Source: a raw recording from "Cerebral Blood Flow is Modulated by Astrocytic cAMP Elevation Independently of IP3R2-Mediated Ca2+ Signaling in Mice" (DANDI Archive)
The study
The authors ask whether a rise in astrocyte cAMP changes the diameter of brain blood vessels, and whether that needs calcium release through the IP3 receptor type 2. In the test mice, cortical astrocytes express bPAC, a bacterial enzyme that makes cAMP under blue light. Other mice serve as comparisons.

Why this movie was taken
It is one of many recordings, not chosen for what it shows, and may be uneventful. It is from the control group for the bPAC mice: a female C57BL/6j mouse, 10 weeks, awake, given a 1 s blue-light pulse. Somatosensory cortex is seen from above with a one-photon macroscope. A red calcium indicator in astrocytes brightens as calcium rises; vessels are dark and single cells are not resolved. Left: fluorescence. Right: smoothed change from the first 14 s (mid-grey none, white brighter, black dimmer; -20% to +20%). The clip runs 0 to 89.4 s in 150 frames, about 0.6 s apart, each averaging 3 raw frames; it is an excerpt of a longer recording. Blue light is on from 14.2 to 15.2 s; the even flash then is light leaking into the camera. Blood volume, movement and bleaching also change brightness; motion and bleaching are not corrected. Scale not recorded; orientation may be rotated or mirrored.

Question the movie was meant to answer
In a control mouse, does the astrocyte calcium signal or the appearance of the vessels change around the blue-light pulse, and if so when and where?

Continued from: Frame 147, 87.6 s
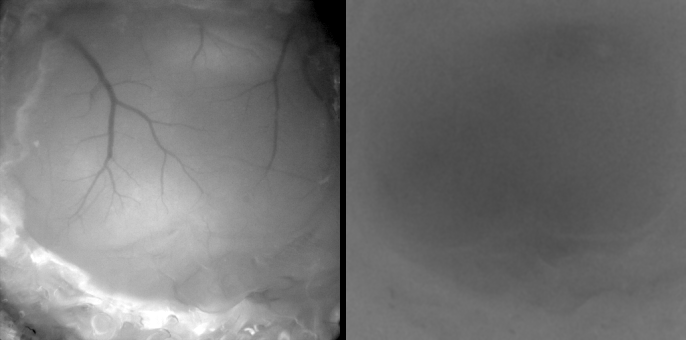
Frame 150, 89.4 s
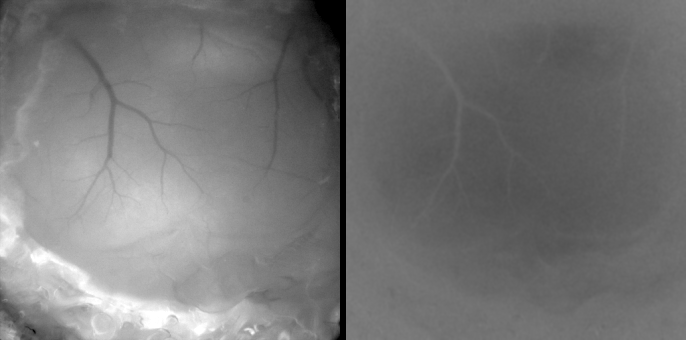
The vessels probably lose some blood as the clip ends, while the astrocytes stay quiet. The largest tree, invisible against its tissue at 87.6 s, emerges as a faint pale trunk at 88.2 s, extends into its lower branches by 88.8 s and is clearest at 89.4 s, when the other two trees join it. The trunk is still a few percent below baseline, so it has recovered part of its brightness rather than exceeded rest. The cortex stays roughly 7% below baseline, lifting only slightly by the last frame, with no bright patch among the lower branches.

Single pale lines without paired edges argue against a sideways shift, and their growth over about a second fits slow constriction or falling haemoglobin. A focus change affecting all trees remains possible, and calibre does not measurably change. Similar paling preceded the calcium rises near 70 and 82 s, but also occurred without one at 64 s, so a sixth episode cannot be assumed. More than 70 s after the pulse, this ongoing fluctuation gives no reason to invoke the light.

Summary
Astrocytes across the cortex share irregular calcium episodes, probably driven by noradrenaline released during arousal, while haemoglobin in the vessels they wrap shades their fluorescence. In this awake control, calcium rose before the pulse, peaking about 8% above baseline at 10.8 s. The light at 14.4 s mostly leaked into the camera. A small, even rise to about 3.5% at 16.2 s then fell below baseline by 17.4 s. Four further episodes peaked near 28.5 s (13%, nearly 20% locally), 51 s (16%), 72 s (7%) and 83.4 s (3%). Measured from the trough before each, the five rises are about 11, 17, 22, 13 and 10 percentage points, because the quiet level sinks to nearly 8% below baseline. Low calcium, added blood and slow drift may all contribute to that. The largest vessel tree paled before or early in most episodes, darkened against tissue as the signal fell, then blended into dimmed tissue. Its trunk looked about 2% narrower than average before the peaks and about 1% wider 3 to 4 s after them, up to 4% at 33 s. These changes are near the image's limit and no calibre change is visible by eye.

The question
The movie answers partly. Both the astrocyte signal and the vessels' appearance change, but nothing clearly follows the light. The 14.4 s brightening includes tissue outside the cortex, so it is leak. The small rise at 16.2 s is the only candidate response. It was higher than at 15.6 s, so it is not a fading glow; the signal had turned upward and the vessels had paled at 13.8 s, before the light; and another awake recording of this mouse shows no such rise after the same pulse. The next calcium episode came about 12 s later, and a similar one preceded the pulse, so a spontaneous origin is more likely. A small or delayed effect cannot be excluded, and blood volume limits the calcium reading.

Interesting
1. The tissue beside the largest tree's lower branches led or rose most in several episodes, and was among the dimmest at 66.0 s. Larger swings both ways suggest stronger labelling, less background glow, or more blood there; more responsive astrocytes could add to the rises. I am confident of the recurrence, not the cause. Two-photon imaging with expression mapping would test it.

2. Vessel paling, calcium rise, vessel darkening and tissue dimming recurred in that order, with vessels darkest 1 to 2 s after the calcium peak. Sideways shifts stayed below about 5% of the trunk's width, fixed tissue stayed sharp, and the trunk narrowed as it paled, whereas defocus would widen it. Blood loss and then filling is therefore likelier than movement or focus. The same order appears in another awake recording of this mouse. In other awake mice, large veins lose blood at locomotion onset before pial vessels fill (PMC11931294), so constriction is not the only route; paling near 58 and 64 s preceded no immediate episode. Vessel typing and two-photon diameter imaging, with pupil and movement tracking, would test this.

3. Episodes lasted only about 2.5 to 5 s at half height and collapsed within about two seconds, fast for an astrocyte population. Haemoglobin may shorten the apparent calcium signal, since in other work its effects can rival activity signals (PMC12119086); I am moderately confident. A calcium-insensitive astrocyte fluorophore or simultaneous reflectance imaging would measure this, and noradrenergic blockers would test the trigger.

